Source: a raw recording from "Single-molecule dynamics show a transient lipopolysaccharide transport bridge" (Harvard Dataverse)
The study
The authors label one subunit of the machine (LptA, B, C, D or E) with a dye and film single molecules in bacteria, inferred to be live Escherichia coli. By general knowledge, these proteins carry LPS from the inner to the outer membrane. Fast recordings serve for tracking; slower ones, like this, for spot lifetimes.

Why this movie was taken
It is one of several recordings collected to compare cells with and without arabinose induction of an LptC-LptA fusion protein. This is an uninduced control, without arabinose. Grey spots are labelled LptB, the cytoplasmic ATPase of the inner-membrane complex; the subunit is inferred from strain numbers, and the tag and dye are unknown. TIRF lights only the cell side next to the coverslip. Cell outlines are not shown. Single panel, 150 frames 0.50 s apart, 0 to 74.8 s, the start of a 200 s recording; no stimulus during it. The view is a spot-rich 30.7 µm crop, 0.080 µm per pixel, smoothed, background-subtracted, with fixed contrast and no bleach or drift correction. Spots can also vanish by bleaching, blinking or leaving the lit zone; some may be dye stuck to the glass.

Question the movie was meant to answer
Without fusion induction, how long do individual LptB spots last, and do they stay in place or move?

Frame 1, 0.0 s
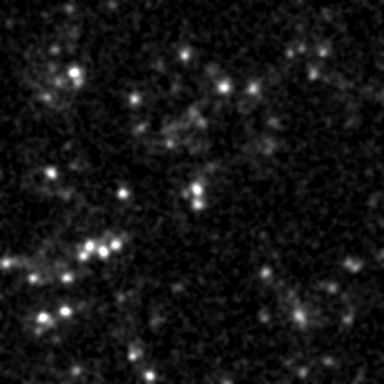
LptB is the cytoplasmic ATPase of the machine that moves LPS to the outer surface of E. coli. From other work, two LptB subunits sit beneath LptF and LptG in the inner membrane, and ATP hydrolysis drives LPS out of that membrane onto LptC. LPS then crosses the periplasm along a bridge of LptA to LptD-LptE in the outer membrane. A bridged complex should be tethered to the nearly immobile outer membrane, whereas an unbridged one should drift within the inner membrane. LptB's dwell and motion could therefore report indirectly on bridging, here without induction of the LptC-LptA fusion.

At the start, many LptB molecules are already concentrated enough in one place to form compact, near diffraction-limited spots. Four lie in a row about 2.7 µm long, which would fit along one cell, though no outline confirms this. Spots differ in brightness, perhaps because an LptB dimer can carry two labels, because neighbouring complexes overlap, or because they sit at different depths in the TIRF field. Fainter haze around some groups may be LptB moving during the exposure, deeper molecules, or cell autofluorescence. Sharpness hints at slow or tethered complexes, but one frame cannot establish immobility or exclude dye stuck to the glass.

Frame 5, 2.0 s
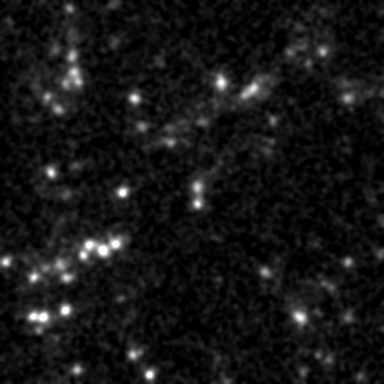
LptB is behaving as two populations: some molecules hold still while others keep moving. The row of four and several isolated spots stay within about a spot width for 2 s, as expected if these LptB are held in bridged complexes, although dye stuck to the glass would look the same.

Elsewhere, LptB changes within one or two frames. Beside a steady spot in the lower-left group, a smear at 1.5 s becomes a compact neighbour by 2.0 s, probably a mobile LptB slowing or being captured. In the upper middle, a steady LptB seems to stretch into a streak by 2.0 s, but it keeps its place and brightness while a dimmer signal lies about 0.9 µm away, so a second, mobile LptB has probably come alongside. Another nearby spot dims between 0.5 and 1.5 s while fainter signals line up between it and a steady LptB about 4 µm away. By 2.0 s a single bright spot sits 0.4 µm from that steady one's first position, so the fading LptB more likely departed along this line than bleached.

The haze reshapes between frames around steadier spots, which favours mobile LptB over constant autofluorescence. Two seconds is too short to give the lifetimes of the persistent spots.

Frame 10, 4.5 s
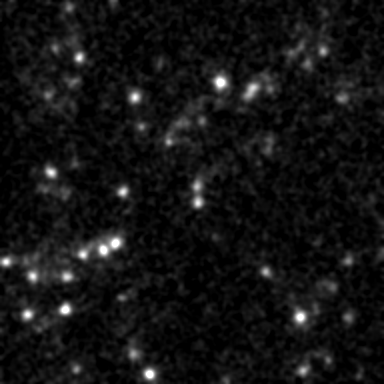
LptB keeps exchanging between brief stops and free movement, while the longer-lived class stays put and gains members. In the upper-left group, compact spots form, shift and disperse within one or two frames, yet remain within about a micrometre. This fits mobile inner-membrane complexes confined by one cell and pausing only briefly, though one LptB there has held its site since 2.5 s.

In the lower-left pair, the original LptB is gone by 3.0 s, while the newcomer settles about 0.4 µm from its first stop by 2.5 s and holds to 4.5 s, so a mobile complex was probably captured as its neighbour was lost. The steady upper-middle LptB keeps its site and brightness while the streak beside it shifts, which supports a second, mobile molecule there rather than release.

One of the row of four dims at 4.0 s and has vanished by 4.5 s, while its neighbours stay. A local loss excludes general focus drift; unbinding, or bleaching of perhaps two labels in turn, remains possible. Several isolated LptB have now held position for 4.5 s, a minimum lifetime that fits tethering through a bridge but does not exclude glass-bound dye.

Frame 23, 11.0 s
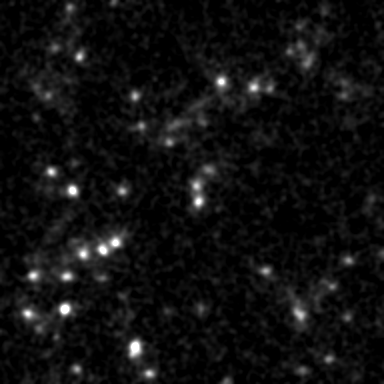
LptB joins the long-lived class within this interval, so that class is not simply a fixed set of dye spots stuck to the glass since the start. In the left group, diffuse LptB signal present at 6.5 s gives way by 7.0 s to a bright, compact spot that holds its place to 11.0 s. A mobile complex was probably captured there, perhaps by bridging, for at least 4 s. The earlier arrivals in the lower-left and upper-left groups are also still in place, after about 8.5 s. Near the bottom, a weak site brightens abruptly by 9.0 s and becomes elongated, then fluctuates; a second LptB arriving beside the first is likely, though blinking could contribute.

Other LptB stops end: a spot at the left margin disappears between 8.5 and 9.0 s, and one in the upper-right group by 7.5 s, each within a frame or two. Bleaching and unbinding are indistinguishable here. The three remaining row members and several neighbours have now stayed put for 11 s, while diffuse LptB in the upper middle keeps rearranging along an elongated path, as expected for motion confined within a cell's membrane.

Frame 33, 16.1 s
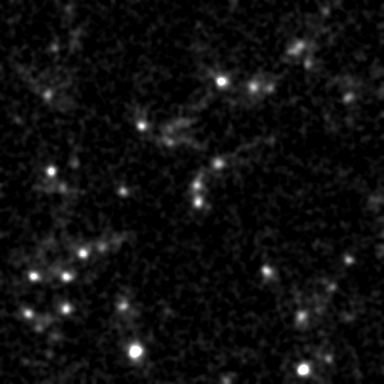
Several long-lived LptB stops end in this interval, at least seven in 5 s, so holding position for 11 s does not mean permanent anchoring. Of the three remaining row members, the middle one is lost between 14.1 and 14.6 s and the outer one between 15.6 and 16.1 s, leaving one bright spot. A weak LptB is then seen about 0.5 µm from the lost middle member, holding its place from 14.6 s; its brighter neighbour may have hidden it before. The whole field softens at 14.6 and 15.1 s, probably from a brief focus change, but both row members are still missing when neighbours sharpen again. Abrupt loss fits single-label bleaching or unbinding.

In the left group, the bright LptB that arrived by 7.0 s disappears between 13.1 and 13.6 s, a stop of roughly 6 s. The upper-left LptB in place since 2.5 s is lost by 13.1 s, a stop of about 10 s. The elongated site near the bottom becomes one round spot, supporting two LptB there earlier. Arrivals continue too: a weak site at lower right brightens sharply by 16.1 s, more than refocusing alone would explain, perhaps by capturing another LptB.

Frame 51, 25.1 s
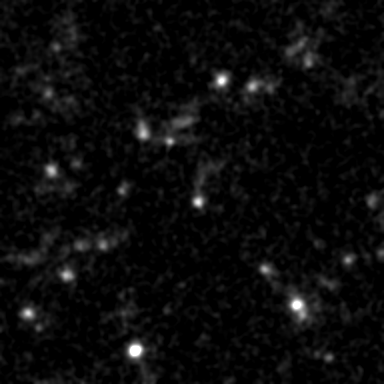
LptB keeps turning over at individual sites while a persistent subset holds on, but losses of bright sites outnumber arrivals, as bleaching without replacement would produce. The last of the original row of four is lost between 17.6 and 18.6 s. Separate spots then appear 0.3 to 0.6 µm from its place at 19.6 and 20.6 to 21.1 s, so mobile LptB pausing nearby is likelier than blinking at one site.

Brief stops recur along apparently confined paths. In the left group, an LptB spot sharpens beside a steady one by 19.1 s and is gone by 22.1 s. On the upper-middle path, another appears at 22.1 s and has given way to a streak by 25.1 s, probably a mobile inner-membrane complex pausing without lasting capture.

Other stops last longer. A second LptB appears about 0.8 µm from a steady upper-left spot by 17.6 s and remains to 25.1 s. In the centre, one LptB holds its site throughout while its neighbours come and go, so local dynamics differ between molecules less than 2 µm apart.

At the lower right, a bright spot is lost between 17.6 and 18.1 s, whereas another arrives beside a weaker site by 23.6 s.

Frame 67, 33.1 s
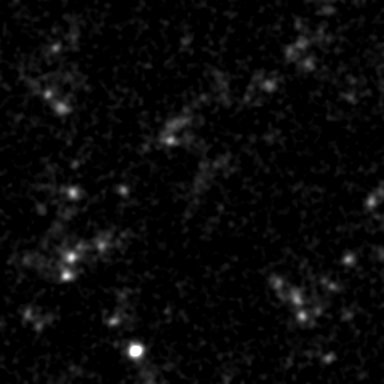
LptB continues to exchange between passing stops and longer-held sites, but long stops now end in numbers: at least six sites, several held since the start, are lost between 25.6 and 32.6 s. In the centre, a second LptB appears about 0.9 µm from the steady one by 26.6 s, lies roughly 1.7 µm away at 27.6 s and is gone by 29.1 s; probably one mobile complex stepping along the cell. The steady molecule dims by 30.6 s and is lost by 31.6 s, while the elongated haze beside it persists, so mobile LptB is still lit there. That favours local unbinding or bleaching over loss of focus.

The bright upper LptB, in place since 2.0 s, briefly gains a neighbour at 31.1 to 31.6 s, but both are missing by 33.1 s; joint departure or coincidence would look alike.

Arrivals replace some losses. A lower-left LptB appears by 31.6 s and stays to 33.1 s, and others appear in the left and upper-left groups. On the upper-middle path, one LptB holds still beside a shifting streak, so tethered and mobile complexes probably share one membrane. The brightest bottom spot keeps its place at saturated brightness, which could hide bleaching steps and leaves glass-bound dye possible.

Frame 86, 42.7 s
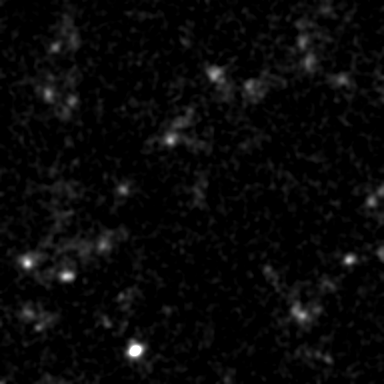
LptB keeps the same mix of brief stops and long holds, with no sign of a drift toward either state. In the lower-left pair, one LptB weakens from 36.1 s and is lost by 37.6 s, while its partner, 1.4 µm away, holds its site to 42.7 s. Nearby, diffuse LptB at 38.2 s gives way to a compact spot by 39.7 s, which has brightened by 42.7 s about 0.3 µm away: probably a mobile complex captured, though loosely, or replaced by another.

One left-side LptB is missing from 33.6 to 35.1 s, is back within 0.3 µm from 35.6 to 37.1 s and is then lost. A return so close could be blinking, which would split one stop into two. But bright LptB also occupied this place from 7.0 to 13.1 s and again at 26.1 s, so repeated capture at one site is at least as likely.

Just above the bright bottom spot, LptB takes positions about 1 µm apart at 36.1, 38.2 and 39.7 s, then is lost, consistent with one complex moving along a cell. On the upper-middle path, a neighbour pauses at 34.6 to 36.1 s while the stationary LptB stays; its site has carried signal in every frame since the start, a hold of up to 42.7 s.

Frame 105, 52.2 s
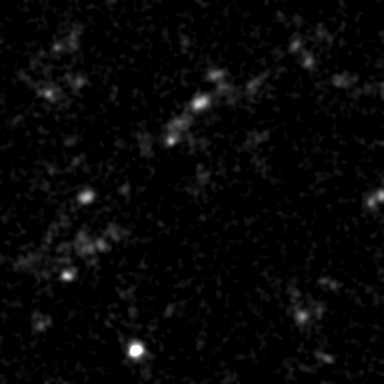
Mobile LptB is roaming within what are probably single cells, while tethered LptB nearby keeps its place. In the central haze, a streak hovers within about 1 µm from 43.7 to 46.2 s, and a compact spot forms about 3 µm further along the path by 47.2 s, then disperses by 49.7 s. Fainter signal already lies near that second place at 45.2 to 46.2 s while the streak is still present, so at least two molecules are involved and one complex need not have made the whole trip.

Two compact LptB spots also appear by 50.7 s, one left of centre and one on the upper-middle path. Each shifts 0.6 to 0.9 µm by 52.2 s, so compactness alone does not show tethering. Beside the second, the stationary LptB site has been occupied in every frame since the start.

The loosely captured lower-left LptB blurs at 44.2 s, recondenses, sits about 0.8 µm away at 49.2 s and is missing from 51.2 s, favouring brief repeated stops over one firm bridge. Its neighbour holds throughout. A right-hand LptB that had held since the start is lost abruptly by 49.7 s, by bleaching or unbinding after about 49 s.

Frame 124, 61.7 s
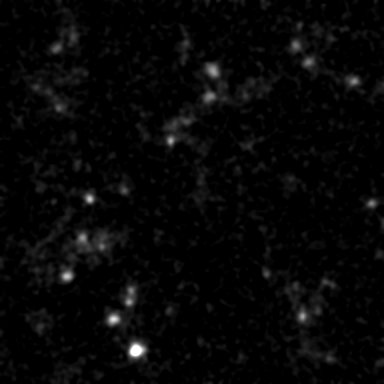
LptB stops of very different length are running side by side, probably in the same cells. Left of centre, a spot elongated at 52.2 s is compact about 0.3 µm away by 53.7 s and holds there to 61.7 s, so a mobile LptB probably settled. In the lower-left haze, a weak LptB keeps its site throughout, while a bright one appears beside it at 59.2 s and is gone by 61.7 s, a stop of under 3 s. The dimmer spot then seen about 1 µm away was already visible beside the bright one, so it need not be the same molecule.

Above the bright bottom spot, LptB alternates between spots and smears, ending as a compact spot plus a separate elongated signal. At least two molecules now share this region, weakening my earlier one-complex reading there.

An upper-left LptB whose site had been occupied since the start is lost by 61.7 s, after about 61 s, as a fainter spot appears 1.3 µm away; release is possible, but so is bleaching with an unrelated arrival. An upper-right LptB wanders over about 0.7 µm, is missing from 56.7 to 58.7 s, then flickers at nearly one place from 59.2 s, more like a mobile complex returning than a blinking fixed one.

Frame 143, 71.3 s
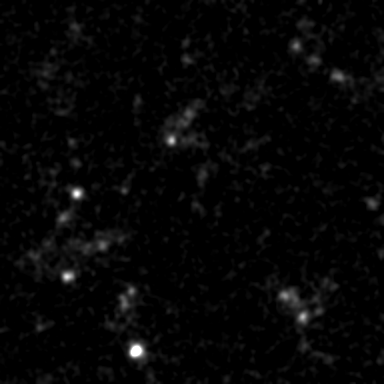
LptB ends several of its longest stops. An upper-right site occupied since about 2 s empties at 64.8 s, and an upper-left site occupied since the start empties at 67.3 s, carries signal again at 68.8 to 69.8 s and is then dark: blinking or recapture, then loss. The left-of-centre molecule that settled by 53.7 s holds to 67.3 s, at least 13 s, and is lost by 67.8 s. An LptB then appears about 1.3 µm away at 68.8 s and is bright by 70.8 s. Release and recapture along one cell fits, as does bleaching with an unrelated arrival; the new place is within about 0.4 µm of where LptB stopped earlier in the left group.

Above the bright bottom spot, a weak LptB keeps its site throughout, while a brighter one appears beside it by 66.3 s, shifts only slightly and disperses by 71.3 s. This supports two molecules with different mobility there.

On the upper-middle path, two LptB are gone by 63.3 s, one of them after holding nearly one place for about 19 s; shorter pauses at 64.8 and 69.8 s give way to haze or a streak. The stationary LptB at the path's end outlasts them all. At lower right, haze beside a persistent LptB condenses by 71.3 s, perhaps a new capture.

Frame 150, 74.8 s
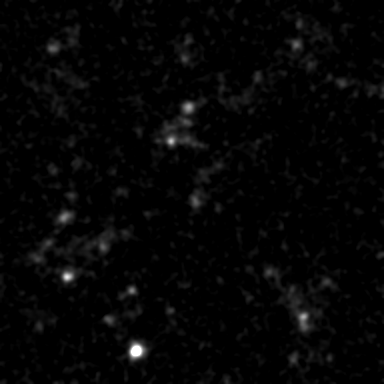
LptB ends this stretch with the same mix, tethered-looking molecules beside ones that stop only briefly. Above the bright bottom spot, at least three LptB share a line at 71.8 s. The outer signal is missing at 72.3 s while the middle one brightens sharply, and two separate spots are back by 73.3 s. Two mobile complexes probably overlapped without binding, beside a weak LptB that never moves.

The bright left-hand LptB dims at 72.3 s and is lost by 73.3 s, probably the recent arrival and thus a stop of about 4 s; bleaching is equally possible. Its neighbour, 2.2 µm away, remains. The lower-right condensation shifts and disperses by 74.8 s, so my suggested capture was at most transient.

Without induction, stops thus range from under a second to tens of seconds, bridging being one plausible cause of the long ones. The sites at the upper-middle path's end and in the lower left have carried signal for all 75 s. The bottom spot has kept its place since it brightened at 9 to 13 s and may be glass-bound, so bleaching controls and cell outlines are needed before reading lifetimes as bridge lifetimes.

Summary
LptB powers LPS extraction from the inner membrane. From other work, its complex connects through an LptA bridge to LptD-LptE in the outer membrane [PMC9972910]. Another inner-membrane protein, TolA, becomes nearly as immobile as outer-membrane proteins when linked to them by a colicin [PMC5852019], so bridging should slow LptB. Here LptB showed both long holds and movement. All four of the original row were lost between 4.5 and 18.6 s, mostly within a frame. Other stops began and ended in view: a left-group LptB from 7.0 to 13.1 s, an upper one from 2.0 to 32.1 s, and one left of centre from about 53 to 67.3 s. Sites at the end of the upper-middle path and in the lower left carried signal in every frame. Between them, streaks and short pauses suggest complexes diffusing within single cells.

Bright compact spots fell from about 22 to 6 in the first 33 s and then levelled off, so this was not a plain steady state; bleaching probably depleted the long-lived class. Of 39 sites occupied in the first 4 s, 22 remained at 20 s and 5 at the end.

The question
The movie answers this partly. LptB does both: some molecules stay in place while others move. Visible stops range from under a second or two, through about 6 s (7.0 to 13.1 s), 8 s (17.6 to 25.6 s), 14 s (53 to 67.3 s) and 30 s (2.0 to 32.1 s), to sites occupied for all 75 s. Motion is clearest from 51.2 to 52.7 s, when a spot left of centre shifts about 0.9 µm before settling.

True binding lifetimes remain unresolved. Bleaching shortens stops, blinking may split them, and replacement or glass-bound dye lengthens them. Half-second sampling blurs fast molecules. Bridging is inferred. One other uninduced and one induced recording also lose most of their first sites by 75 s (29 to 7 and 39 to 7), so single fields do not show an effect of the fusion.

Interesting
1. LptB may return to preferred sites. One left-group place holds a spot at 7.0 to 13.1, 26.1 to 27.1, 32.6 to 33.1, 35.6 to 37.1 and 68.8 to 72.3 s, always within about 0.4 µm. The central site, emptied at 31 s, has spots within 0.3 µm at 67.8, 70.3 and 74.3 s. This could mark clustered LptD, or be chance or blinking. Confidence: low. Test: image labelled LptD alongside LptB and compare returns with randomised positions.

2. Some LptB stops look loose. The lower-left molecule shifts, vanishes and recondenses between 39.7 and 56 s. It might be an incomplete bridge or a complex that reforms bridges nearby; several molecules could mimic it. Confidence: low to moderate. Test: faster tracking with sparser labelling, LptA depletion, and ATPase-dead LptB.

3. The mobile haze outlasts many stationary spots: above background it keeps about four-fifths of its signal at 33 s and over half at 74.8 s, while bright spots fall to about a quarter. Mobile LptB may be replenished from the unlit side of the cell while held molecules bleach in place, which would bias lifetimes; autofluorescence may contribute. Confidence: moderate for persistence, low for cause. Test: vary laser exposure and interval, and image unlabelled cells.

